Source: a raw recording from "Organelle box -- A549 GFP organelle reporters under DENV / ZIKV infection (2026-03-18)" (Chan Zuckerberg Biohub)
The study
Live A549 human lung adenocarcinoma cells, each well carrying one GFP-tagged organelle marker, were imaged in 3D every 6 h on a spinning-disk confocal. Conditions were Dengue virus infection, Zika virus infection and two uninfected replicate wells.

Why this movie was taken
It is one of 18 uninfected control fields for the RAB11A marker (this one from well A6), for comparison with 9 Dengue and 9 Zika fields. Left: GFP-tagged RAB11A, a marker for recycling endosomes, as a maximum projection that may not span the cells' whole depth. Right: one plane of label-free phase, reconstructed from brightfield. Scale 0.353 µm per pixel. There are only 4 frames, at 0, 6, 12 and 18 h after the first frame, so cells can move, divide or detach unseen between them. Filming began a few hours after virus was added to the infected wells. GFP is shown with gamma 0.7 and fixed contrast; the brightest parts can saturate. Bleaching, drift and focus are uncorrected. Machine-predicted nucleus and membrane channels are not shown. Fields of one well may overlap and are not independent replicates. The field was not chosen for what it shows and may be uneventful.

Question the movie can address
Without virus, do the RAB11A signal, the cells' appearance and the cover of the field change over 18 h, and if so how?

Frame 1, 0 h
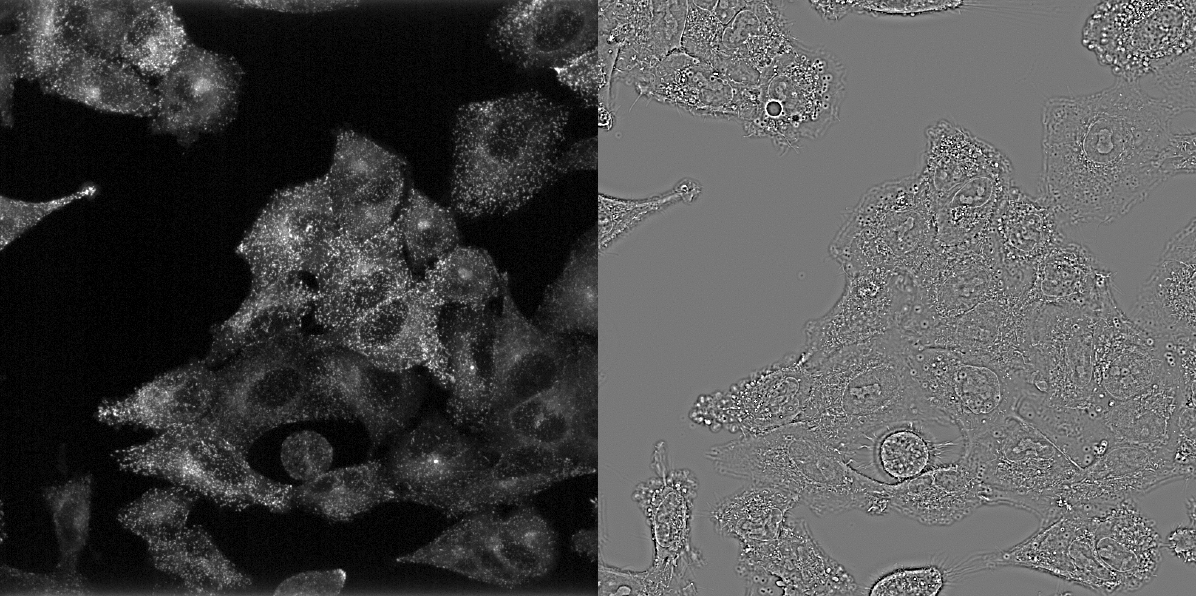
These A549 cells are lung adenocarcinoma cells that grow as flat, spreading epithelial islands, and GFP-RAB11A reports the recycling endosomes inside them. RAB11A is a small GTPase: in its GTP-bound form it sits on endosomal membranes and recruits effectors and motors that return internalised receptors and adhesion proteins to the surface. In many cells these membranes gather near the centrosome and exchange carriers with the periphery along microtubules. This uninfected field asks how that system drifts over 18 h of ordinary growth, the baseline against which Dengue or Zika effects must be judged.

At the start, the cells are well attached in islands with open substrate between them. Most carry RAB11A as many scattered puncta, some with a brighter patch beside the nucleus, probably the pericentriolar recycling compartment. Puncta also crowd the tips of a few protrusions, consistent with delivery to the cell edge, though a thicker tip would also look brighter in projection. Neighbours differ: some are strongly punctate, others dim and hazy, perhaps from unequal expression or more cytosolic RAB11A. One cell in the lower island has rounded up, leaving retraction fibres across a cleared gap, and its RAB11A looks diffuse to finely speckled. It is probably in mitosis, but no chromosome marker confirms this.

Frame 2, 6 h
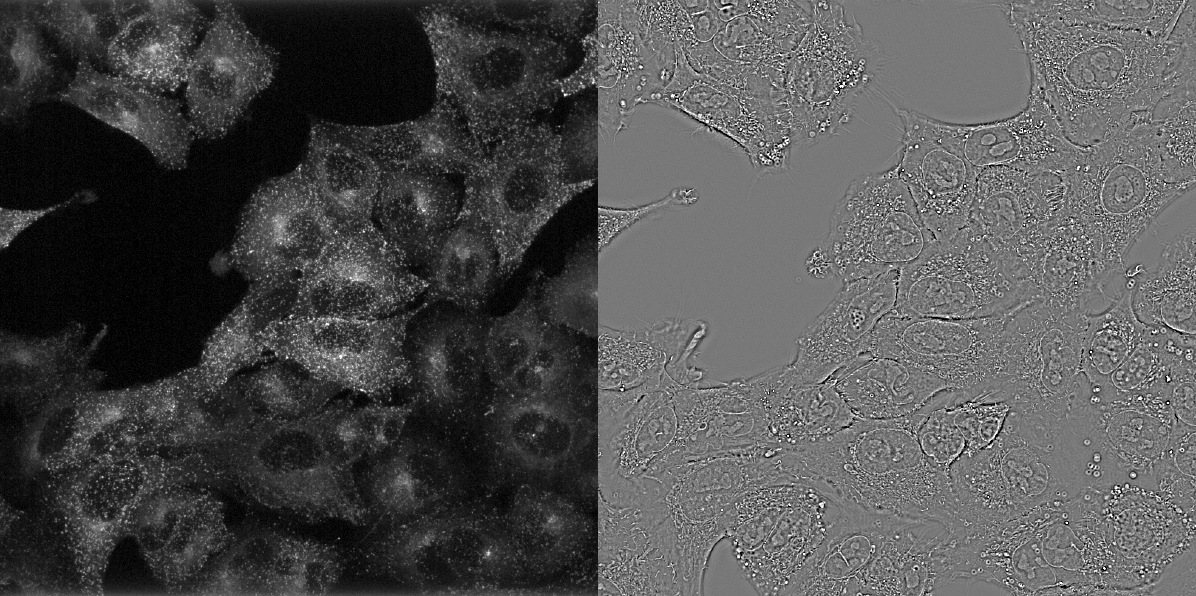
The islands are spreading and joining into a more continuous sheet, raising cover from roughly 60-65% to 80% of the field: the separate cell at the upper right now meets the central island, and cells occupy most of the formerly open substrate along the bottom. Spreading, migration and division could all contribute, and six-hour sampling cannot apportion them. The joined edge facing the upper gap is smooth and concave, as in epithelia whose margin is pulled taut between anchored points, probably by contractile actomyosin, which is unlabelled here.

The rounded cell and its cleared gap are gone, and about 20 µm away two small, compact cells sit pressed together, each with its own RAB11A patch. They are probably its daughters, still respreading after mitosis, although the division itself fell between frames and identity is not proven.

RAB11A stays punctate with juxtanuclear patches, but bright puncta are about 20-30% sparser per covered area. The drop is as large inside the islands as along their free margins, so it gives no evidence that recycling membranes moved toward the pericentriolar pool; flatter cells, bleaching or focus could explain it. One local change is clear: the left-hand protrusion tip has lost its packed puncta and keeps only a faint bulb, probably because endosomes moved back along the process. Neighbours still differ in brightness.

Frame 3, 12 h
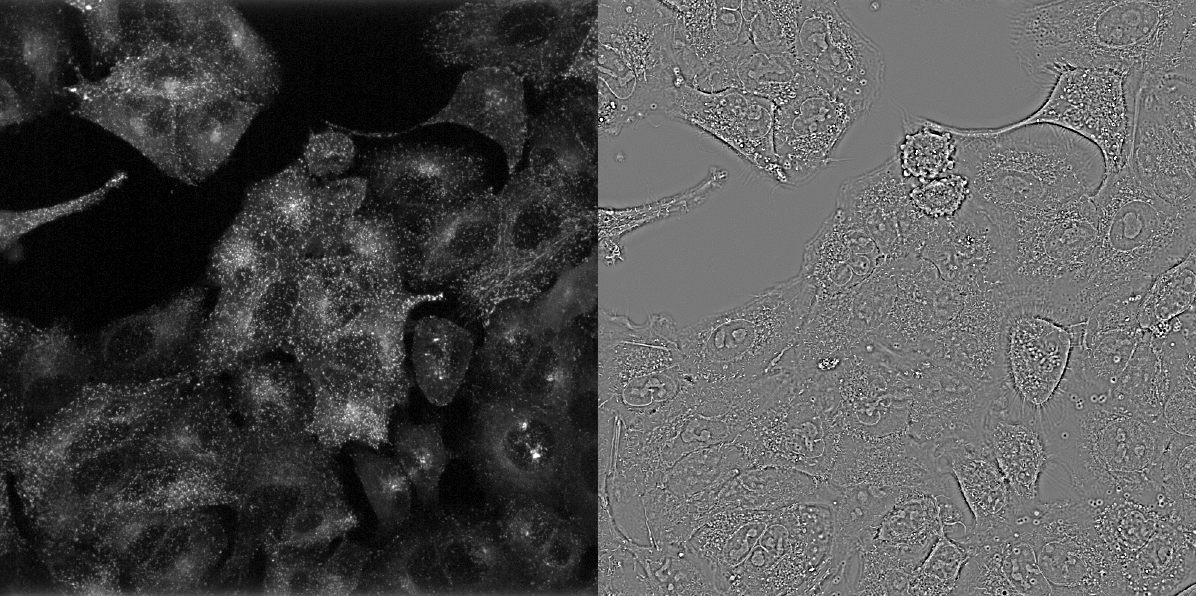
The sheet keeps advancing into open substrate while some of its cells appear to divide. The lower-left margin has moved up into the large gap, and cells now fill most of the wedge on the right. The junction at the upper gap has been rearranged: one cell there is compact and concave-edged, and trails a long process to the central island, probably an adhesion stretched as neighbours moved.

Two small, blebbing round cells sit together at that island's upper edge, and another compact pair lies at the lower right. Both could be recent daughters, though without a chromosome marker rounding for other reasons is possible. In the lower-right pair, each cell's RAB11A cluster lies toward the shared border; in other dividing cells, centrosomes carrying RAB11 endosomes turn toward the cytokinetic bridge before abscission (PMC8933627). Between the pairs, an oval cell has pulled back on retraction fibres. A knot of short, thick rods replaces its nuclear outline, probably condensing chromosomes, and RAB11A forms separate bright foci around them. It is probably entering mitosis.

RAB11A keeps its juxtanuclear patches, and puncta refill the left-hand protrusion, so that loss was reversible; bright puncta elsewhere remain about as sparse as six hours earlier. In the large cell bordering the right-hand gap, RAB11A now also lies in long, nearly parallel streaks, perhaps tubules or carriers lined up on microtubules. One lower-right cell has large bright clusters over its nucleus, where only small bright spots lay before; their cause is unknown.

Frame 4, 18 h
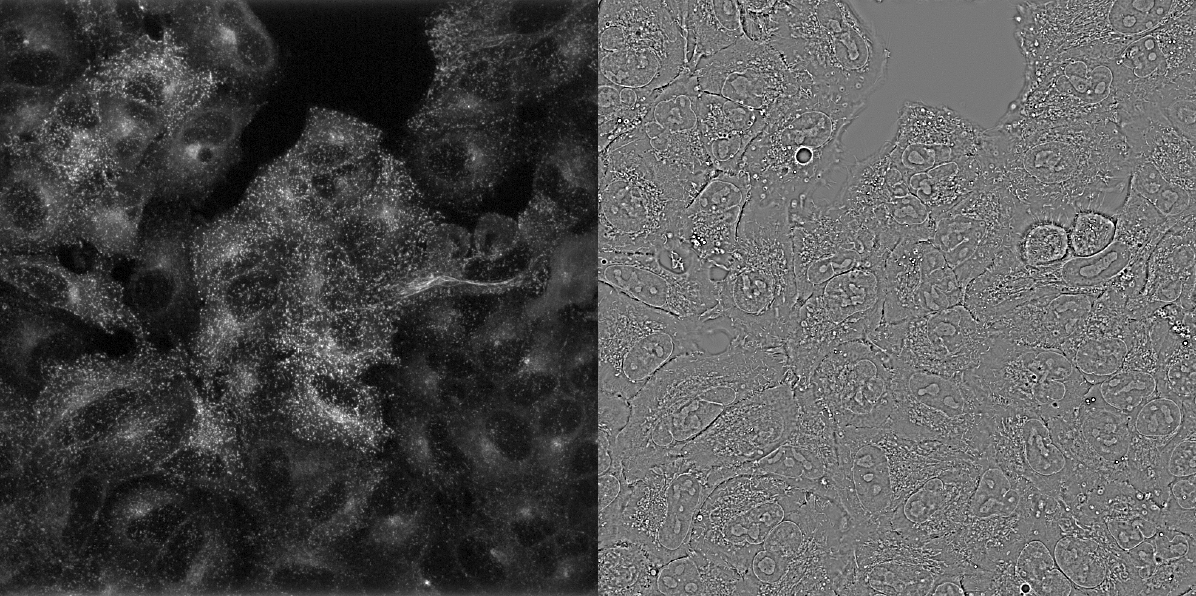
The sheet has nearly closed, with cells over about 95% of the field. Cells from the upper-left island and the lower margin have met across the large left-hand gap, and only the notch at the top and a few small openings remain. Spreading, migration and division probably all contributed.

The blebbing pair at the central island's edge is gone, and flat cells with closely spaced nuclei occupy that area. This fits daughters respreading, though identity is lost between frames. The lower-right pair and oval cell have also given way to flat cells. A new touching round pair on the right is probably late in division: each cell holds a RAB11A-poor bar, and the two bars lie roughly parallel, as separated chromosome sets would.

RAB11A remains punctate with juxtanuclear patches, so growth to near confluence caused no obvious shift in its overall pattern. The long RAB11A streaks have tightened into a dense bundle running past a large nucleus and under the new pair. That nucleus, with its single big nucleolus, suggests this is the cell that already had streaks at 12 h, so they preceded the round pair and are more likely tied to the cell's stretching than to division. Finer streaks also run through a cell at the upper right. One upper-left cell has a RAB11A-free, strongly refractile sphere about 5 µm wide beside its bright patch, a vacuole or lipid droplet; a similar sphere lay in that island at 0 h. The large clusters seen at lower right are no longer evident, so they did not mark a lasting change across the field.

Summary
RAB11A directs recycling endosomes that return internalised receptors and adhesion proteins to the cell surface, partly through a pericentriolar compartment. In these uninfected A549 cells it marked scattered puncta and, in some cells, a juxtanuclear patch throughout. At 0 h, the cells formed islands separated by open substrate, and one rounded cell was probably in mitosis. By 6 h, islands had joined on the right and along the bottom, and a compact pair lay close to where the rounded cell had been, probably its daughters. At 12 h, the lower-left margin had advanced, two further compact pairs suggested recent division, and an oval cell with probable condensed chromosomes held several bright RAB11A foci. By 18 h, cells had bridged the large left gap, leaving the upper notch and small openings, and a new round pair had appeared. Spreading, migration and probable division could all have closed the sheet. Bright RAB11A puncta became sparser between 0 and 6 h and then held steady, with no sign of a shift toward the centrosome. Long RAB11A streaks stood out in a stretched cell at 12 and 18 h.

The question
The movie answers this partly. Cover clearly increases at each step, from about 60-65% at 0 h to about 80% at 6 h, 81-86% at 12 h and 95% at 18 h. Three other uninfected fields, two of them from the second well, close similarly, from roughly 60-65% to 90-97%. Cells become more tightly packed in a continuous sheet, with rounded or compact, probably dividing cells in every frame and no evident widespread death. RAB11A keeps its mixed pattern of puncta and juxtanuclear patches in all four frames. Bright puncta per covered area fall by roughly a quarter between 0 and 6 h and change little afterwards; the three other controls also fall over that first interval. Cells in the lower field are dimmer than the rest from the start, and their mean signal does not drop further after 6 h. The early fall could reflect cell flattening, bleaching or focus as well as RAB11A itself, so it is not evidence of altered recycling, but it is a baseline that infected wells must exceed. Six-hour intervals cannot show trafficking rates, and fields of one well are not independent.

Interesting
1. Long parallel RAB11A streaks lie in a large cell at the right at 12 h and, probably in the same cell, form a dense bundle at 18 h. RAB11A-positive tubules can extend along microtubules from the perinuclear region to the cell cortex (PMC9081326), so these could be tubules or carriers aligned in a stretched cell. The alignment is clear and came before the neighbouring round pair, which argues against a link to division; its cause is uncertain. Second-scale imaging with a tubulin label, then brief nocodazole treatment, would test this.

2. The oval cell at 12 h has a few bright RAB11A foci around probable condensing chromosomes, whereas the rounded cell at 0 h looked diffuse to finely speckled. Endosomes may regroup at different mitotic stages. Confidence is low with one cell each; DNA and centrosome labels with imaging every few minutes would test it.

3. Brightly punctate cells lie together beside dim, hazy neighbours, notably in the central group, and this contrast lasts from 0 to 18 h. This could reflect clonal differences in GFP-RAB11A expression or differences in membrane recruitment. The heterogeneity is clear, but shared lineage is a guess. Lineage tracking, total GFP measured through full cell depth, and endogenous RAB11A staining would separate these.

